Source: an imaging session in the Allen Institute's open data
# A motor cortex neuron that fired after the water, and then before it too

A thirsty mouse could pull a water spout to its mouth by activating one neuron in its motor cortex. At the start of the main block of trials, that neuron was active mainly a second or two after the water came, while the mouse drank, when its activity could earn nothing. Ten minutes later, under a harder rule, the same cell was also bursting ahead of the water, on about half of trials within 1.2 seconds of the start cue. Its average activity had barely changed. Its timing had.

An accident makes the session more informative than planned. In an earlier, six-minute block a tracking fault repeatedly connected and disconnected the neuron from the spout while the cell stayed in view. That shows what the neuron and its neighbours did when it had no control, and how often the task paid out anyway. Everything measured here comes from 20 hand-picked cells in one mouse on one morning.

## The circuit and the task

The cells lay 128 micrometres deep in primary motor cortex, in the upper part of layer 2/3, in a five-month-old female mouse. Excitatory neurons in this layer combine input from sensory cortex, frontal cortex and thalamus, excite one another, and drive the deeper layers that send commands to the body. In this mouse they made the calcium indicator GCaMP6s, which brightens when a cell fires.

Activity is given as percent brightness above a cell's resting level, and changes as points on that scale. A burst means that brightness at least doubled. In population imaging of this kind most isolated spikes go undetected (Huang and colleagues, eLife, 2021), so a quiet cell need not be a silent one.

Each trial began with the spout withdrawing and a sound cue. Whenever the signal from the target neuron exceeded a threshold, the spout stepped forward, faster for a brighter signal. It had ten seconds to cover 6 millimetres, after which a lick released water. The next trial waited until the signal had subsided. Other work with this task, in which targets are chosen for responding weakly to the cue, shows that mice raise the target's activity within tens of trials, while most surrounding cells change little (Daie and colleagues, bioRxiv preprint, 2026).

This mouse had a short rest recording, a first block of 35 trials and, after a break of under three minutes, a second block of 52 trials, of which 49 were rewarded. In the second block the spout followed the target closely (correlation 0.84, against at most 0.35 for any other cell), with a delay of about 50 milliseconds. The mouse sat in a tube and could not run; its training history is unknown.

## The spout could arrive without the neuron

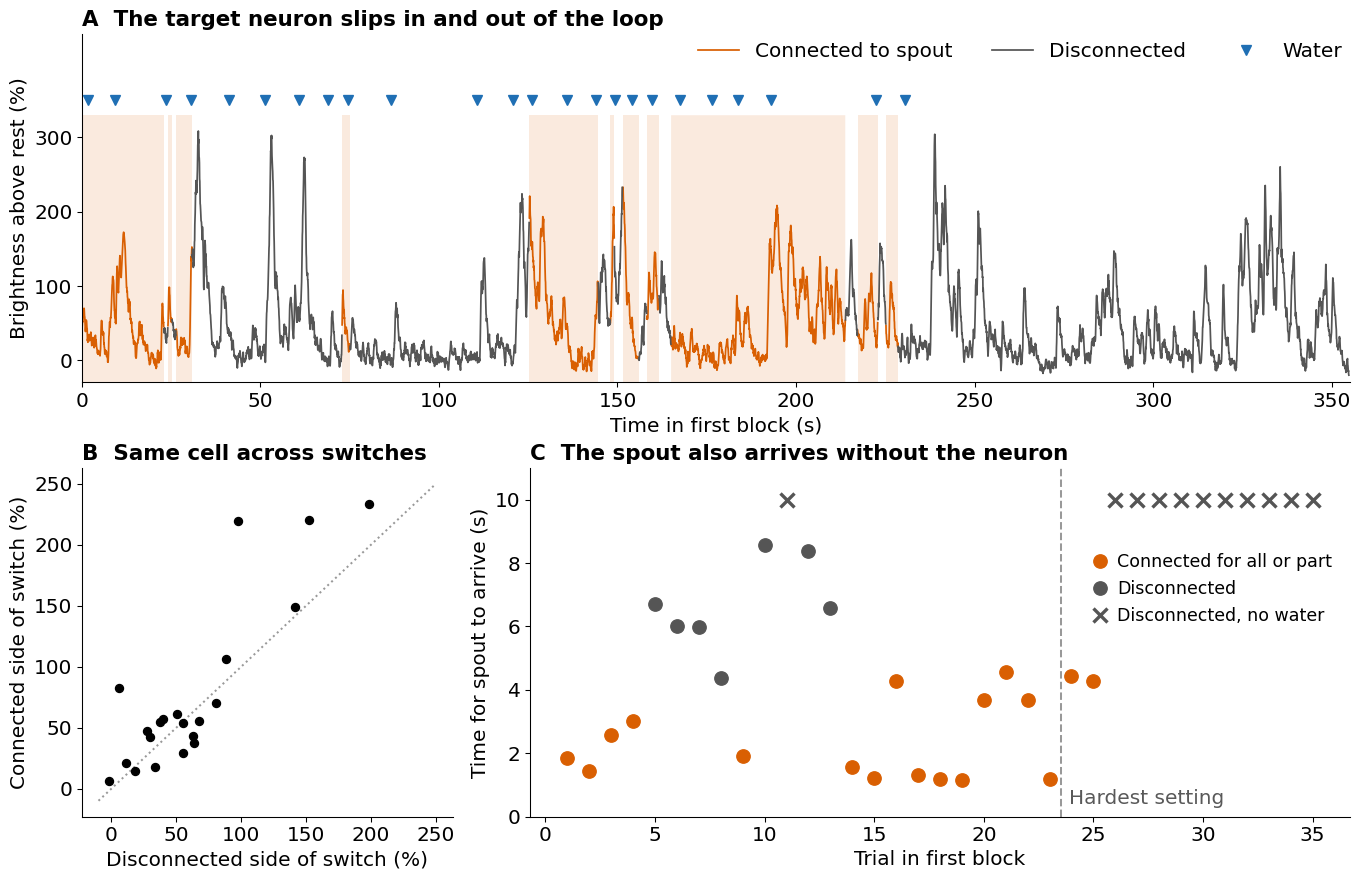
During the first block the microscope's motion tracking jumped 21 times between two positions about 40 micrometres apart. In one position the measuring window that drove the spout lay on an active neuron. In the other it lay on a nearly silent cell, and a different window picked up an active neuron. The jumps were not random: nine of ten reconnections fell within 1.5 seconds of a cue.

These two active neurons were almost certainly the same cell. Brightness just before each jump matched brightness just after it with a correlation of 0.86, whereas no other candidate exceeded 0.45 (panel B). Resting brightness and noise matched too. This cell drove the spout for the whole second block, so one target can be followed throughout. In the first block it was connected for a third of the time.

On all 17 trials in which the neuron was connected for at least part of the spout's journey, the spout arrived, in a median of 1.9 seconds. But it also arrived on 7 of the first 8 trials in which the neuron was wholly disconnected, in a median of 6.6 seconds (panel C). The threshold sat so close to the silent cell's resting brightness that measurement noise and background glow nudged the spout all the way in. Only after the task was made harder did these free rewards stop.

The second block started out similarly lenient: 17 of its first 20 rewards came without any burst before the spout arrived. Early on, then, the neuron decided how soon the water came more than whether it came. A high success rate alone says little about control.

## Under the easy rule, the target mainly followed the water

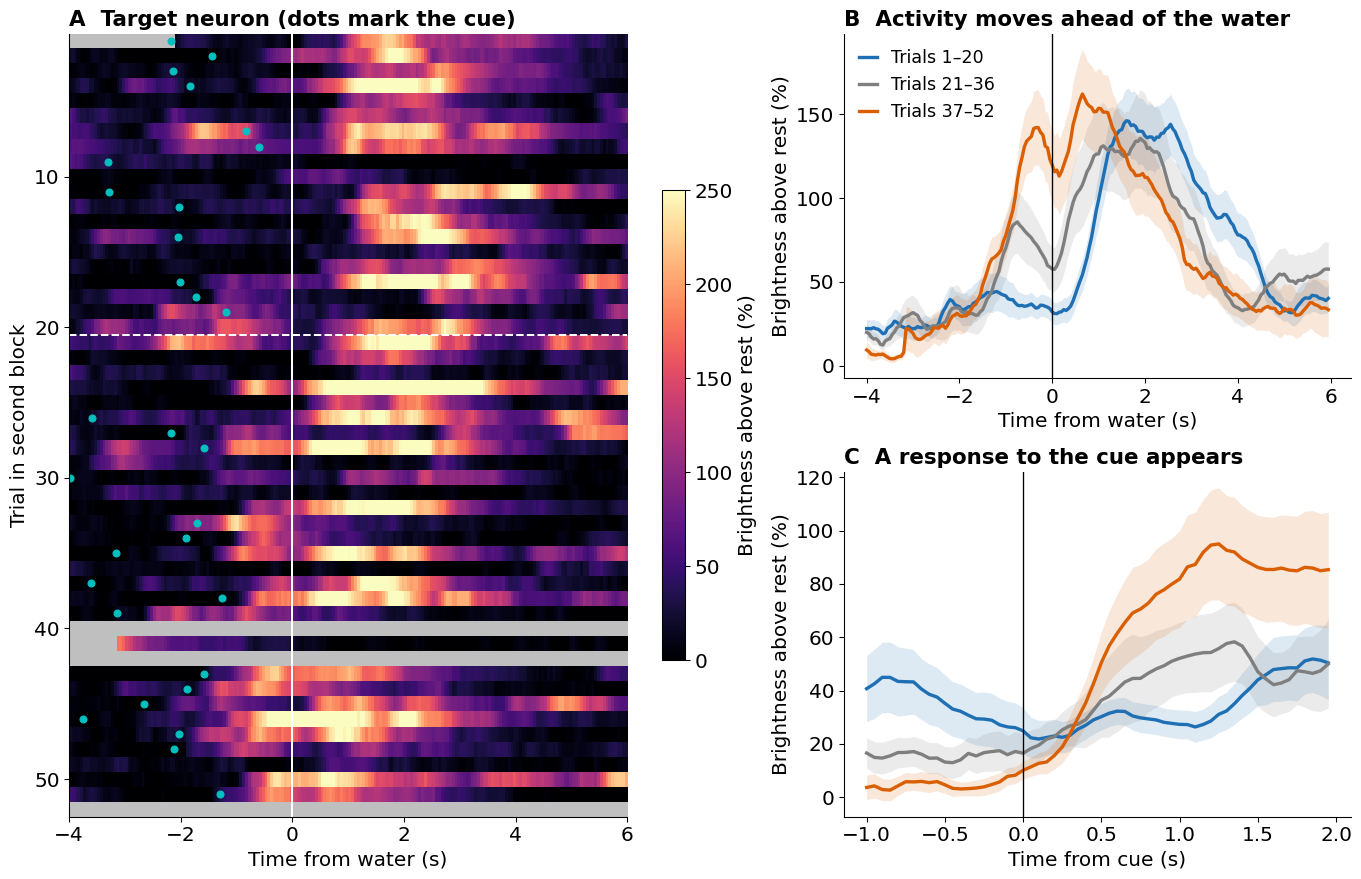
In the first 20 trials of the second block, the target burst after 16 of the 20 rewards (panel A, above the dashed line; grey marks unrewarded trials or missing signal). The burst began a median of 0.85 seconds after the water and peaked at 2.2 seconds, about 230% above rest. In the half second before the water the cell averaged only 35%.

This burst was more than the tail of activity that had moved the spout. After the seven rewards delivered while the neuron was disconnected, it rose on average from 17% to 110%, bursting on four of them. Nor was it a response to the spout's arrival. On nine trials more than two seconds passed before the mouse collected its water. The cell did not rise after the spout arrived (a change of −4 points), but climbed by 88 points after the water (p = 0.004).

Licking may explain part of it. In 28 bouts of unrewarded licking between trials the cell rose by 38 points, of which only 8 remained one to two and a half seconds later. But those bouts lasted about half a second, against 2.2 seconds for drinking, so they cannot separate water from prolonged licking. The response to water was unrelated to lick count (rank correlation −0.09).

The long delay suggests input tied to consumption, such as swallowing or a change of posture while drinking. That is a guess, since licks were the only body movements examined. The burst had a price. Because each trial waited for the cell to quieten, the next cue came a median of 8.4 seconds after rewards followed by a burst, and 3.9 seconds after the others.

## Its activity spread earlier without growing

The experimenter made the second block harder in stages. From trial 21 onward, the spout needed 2.7 times as much signal above threshold for a given speed as it had in trials 4 to 16. The median journey lengthened from 2.0 seconds in the first 20 trials to 4.2 seconds in trials 21 to 36. In the last 16 trials, at the same setting, it was 2.6 seconds, but that recovery could be chance (p = 0.3) and came with the block's only two timeouts.

Bursts now came before the spout arrived: on 3 of the first 20 rewarded trials, 8 of the next 16, and 12 of the last 13 (panels A and B). In the late trials they began about a second before the first lick. Some of this shift is guaranteed, because a harder rule makes rewards more dependent on bursts, even chance ones. Activity at a fixed time after the cue is a fairer test (panel C).

By that test the cell changed. Around a second after the cue it was 7 points below its pre-cue level in the early trials, 28 points above it in the middle ones and 63 points above it in the late ones (trend across trials 0.52; p = 0.001 against reshuffled runs of trials). No other cell showed a significant upward trend. The change survived removal of the background glow shared with quiet cells. Brain motion is an unlikely cause: sideways shifts, sampled about once a second, stayed under 2 micrometres 95% of the time and hardly correlated with the target (about 0.2 at most).

A fresh burst within 1.2 seconds of the cue occurred on none of 19 measurable early trials and on 7 of 15 late ones (3 and 8 if two seconds are allowed). Any quiet moment was followed within 1.2 seconds by a burst about 13% of the time. These prompt bursts began a median of 0.48 seconds after the cue and brought the spout in after 1.5 seconds, against 5.0 seconds on the other hard trials.

Yet the cell's average activity over those three stretches, pauses included, was 60%, 63% and 60% above rest. In the rest recording it had been 58%. Nor did it abandon the water: over the four seconds after reward it averaged 106%, 101% and 105%, though increasingly as a continuation of the earlier burst.

Several things argue against calling this a newly learned skill. Nearly half of the growth in the cue response came from the cell being quieter before the cue. The rise in its absolute level after the cue, from 29% to 68%, was too uneven to be secure alone (rank test, p = 0.12). Rewards slowed from 5.5 per minute in trials 4 to 20 to 4.7 and then 4.4. And in the first block, bursts had already preceded the spout's arrival on 8 of the 17 connected trials, although prompt ones (7 of 34 trials) were little commoner than chance.

One guess is that the mouse tied a pattern it could already produce to the cue, perhaps by starting a posture or mouth movement earlier in the trial. Time and satiety rose with difficulty, so the rule need not be the cause. Daie and colleagues found that learning this task alters local connections, especially those of cells active before the trial starts. Such rewiring could also route the cue to the target, but this session cannot tell these accounts apart.

## Neighbours divided the trial among themselves

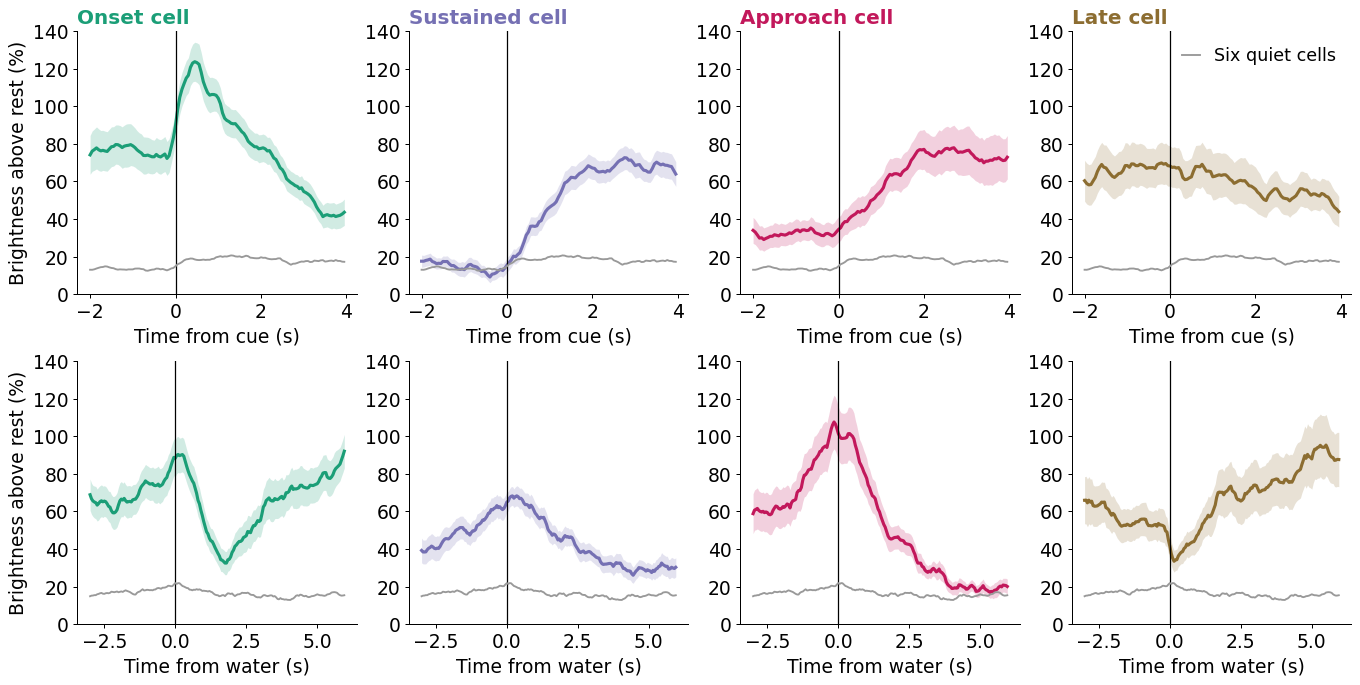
Only 9 of the 20 cells spent more than 1% of the second block bursting, and the typical pair was barely correlated (0.08). Fourteen brightened significantly in the second after the cue. Much of that was a shared glow of about 6 points, visible even in the quietest cells and probably coming from surrounding axons and dendrites, or from arousal. Three to seven cells still responded without it, depending on how it was removed.

Three neighbours had distinct places in the trial. An onset cell jumped by about 50 points and peaked 0.45 seconds after the cue. It began rising as the spout withdrew, at or just ahead of the sound, and it also rose by 52 points during unrewarded licking, yet it fell by 37 points during drinking. A sustained cell climbed by about 60 points over the first three seconds and stayed up until the water. An approach cell ramped up as the spout drew near and peaked around the moment of reward.

A fourth, late cell was only loosely tied to the trial. It rose by about 30 points on average three to six seconds after the water, but that came from large rises after 15 of the 49 rewards; the median change was 2 points. Its abrupt dip at the water also appeared with unrewarded licks and is probably brain movement.

Water mostly ended the neighbours' trial activity. One to two and a half seconds after it, eight cells had dimmed significantly and the target was the only one that had brightened. Only the onset cell sank clearly below its pre-cue level. With the shared glow removed, six dimmed and one other cell showed a small rise. The sustained and approach cells also dimmed after all seven disconnected rewards in the first block, so their pattern did not depend on the target being in control.

These cells probably receive different mixtures of input related to orienting, reaching for the spout and drinking. The slow indicator makes their dimming compatible with simply ceasing to fire, so it is no proof of inhibition. The sustained cell would have made an easy controller, since it rose after the cue on 86% of trials.

## When the water stopped, the target carried on

The first block ended with ten unrewarded trials, the last cut short: two minutes in which the neuron was disconnected and noise no longer sufficed. The target neither gave up nor escalated. It burst on eight of those ten trials, and averaged 47% above rest, against 49% earlier in the block. It evidently had sources of drive that required neither water nor control, as its activity at rest also shows.

Two neighbours may have changed. On the seven earlier disconnected trials that ended in water, the sustained cell had risen by 45 points one to three seconds after the cue and the approach cell by 32. During the run of failures they rose by only 9 and 3 points, though neither drop is secure (p = 0.09 each). Both responded again in the second block. They may need more than the sound: during the failures the spout crept more slowly, and the mouse touched it on only one trial.

## The approach cell fell quiet when the mouse stopped licking early

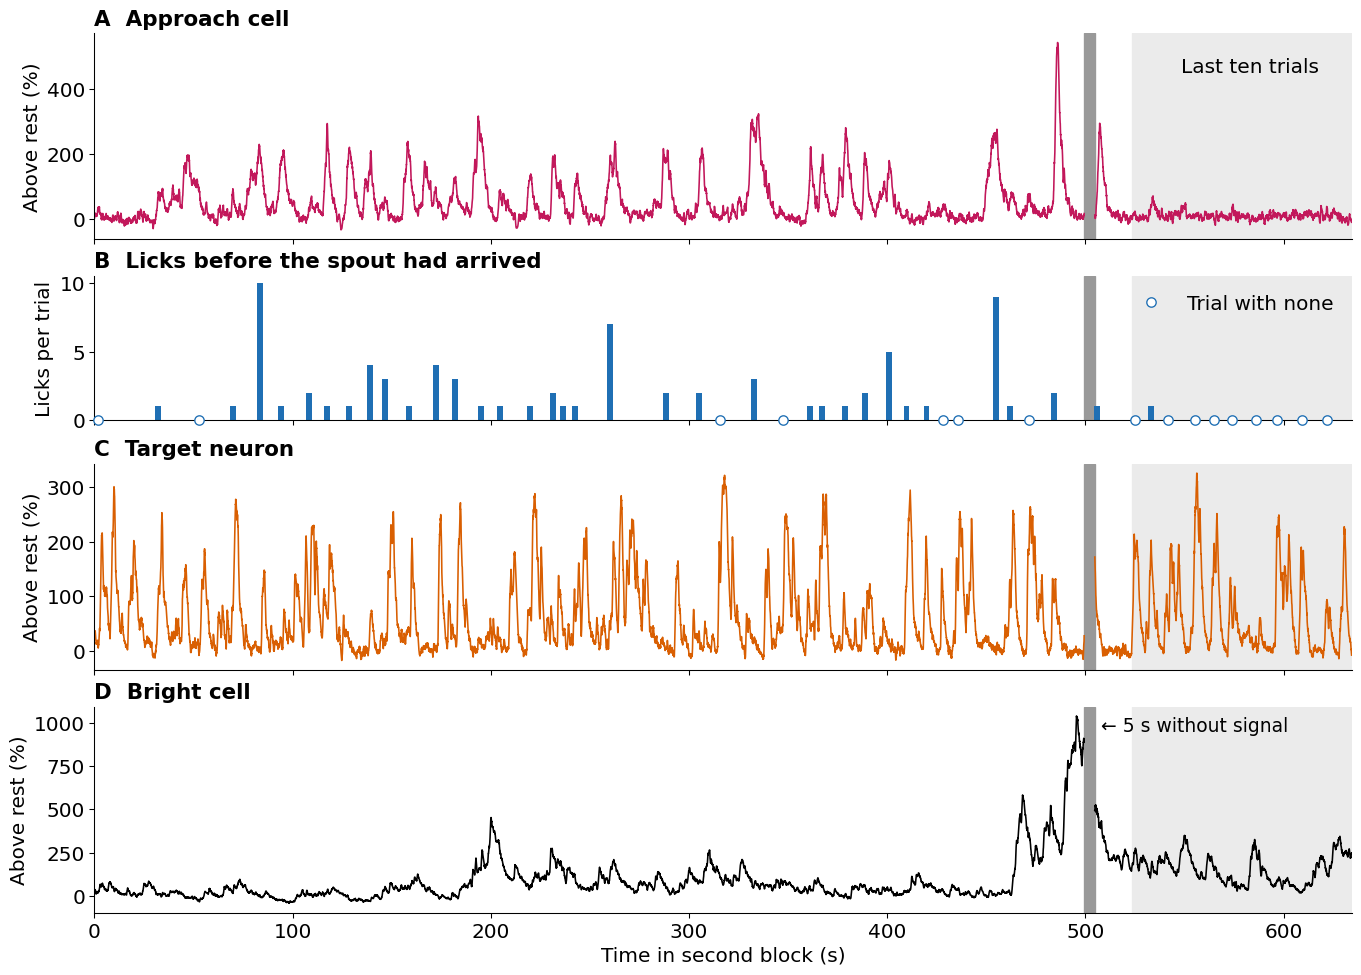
Through trial 41 of the second block, the approach cell averaged 115% above rest in the two seconds around the spout's arrival. On the nine rewarded trials after that it averaged 14%, and it never burst in the last ten trials (panel A). The mouse changed at the same point. It had touched the spout prematurely, typically once and a quarter of a second early, on 33 of 40 rewarded trials, and now did so on 1 of 9 (panel B). It still collected its water, with a median of ten licks.

The link was present before this switch, which was identified after the fact. In the earlier trials the cell reached 132% when the mouse licked prematurely and 34% when it did not. Across the block its activity tracked the number of premature licks even after allowing for the passage of time (rank correlation 0.60) and for the spout's final speed (0.52). Around the spout's arrival it tended to be weak when the target was strong (−0.56).

The cell did not simply report tongue contact. On twelve trials the mouse touched the spout too early, got nothing, and then made no contact for one to six seconds after it arrived. The cell was most active in those pauses, at 200% against 83% on the other trials before the switch, when the mouse was already drinking.

Loss of focus is an unlikely reason for its silence, since its resting brightness was unchanged and the target stayed fully active (panel C). Its activity did correlate with small shifts of the brain (0.40), but those shifts continued after it went quiet.

A plausible guess is that this cell takes part in straining toward a spout that is not quite within reach. When the target delivers the spout in one quick sweep, there is less occasion to strain. Fading thirst or engagement is a real alternative: the switch followed two timeouts, licking between trials had nearly vanished, the late cell's average activity fell from about 80% to 33%, and another neighbour's from 60% to 18%.

## One cell ran on a much slower clock

The most unusual cell was four times as bright at rest as the typical one and had no detectable response to cue or water. It rose and fell over tens of seconds. Nearly eight minutes into the second block it began an episode lasting about 55 seconds, which peaked at more than 1,000% above rest, over twice its previous maximum (panel D). Afterwards it stayed elevated, at a median of 155% against 41% before.

The other cells as a group did not brighten with it, which argues against a change in illumination or a seizure-like wave. Its peak coincided with the block's first failed trial, throughout which the target lay at rest. All signals were lost for five seconds just after the peak, for an unknown reason.

One episode cannot establish a connection, and over the whole block this cell and the target were barely related (−0.12). It may be a neuron that fires in a particular slow state of the animal. It may equally be an unhealthy cell that clears calcium poorly, which its high resting brightness would fit.

## What the session suggests

Within minutes, one upper-layer neuron went from mainly following reward to also answering the cue, at constant average activity and without a matching rise in the 19 cells watched alongside it. Over the same period the mouse's licking changed and three neighbours quietened. Control of a single neuron may therefore come as part of a change in how the whole animal waits for its water. Whether local synapses changed too remains open.

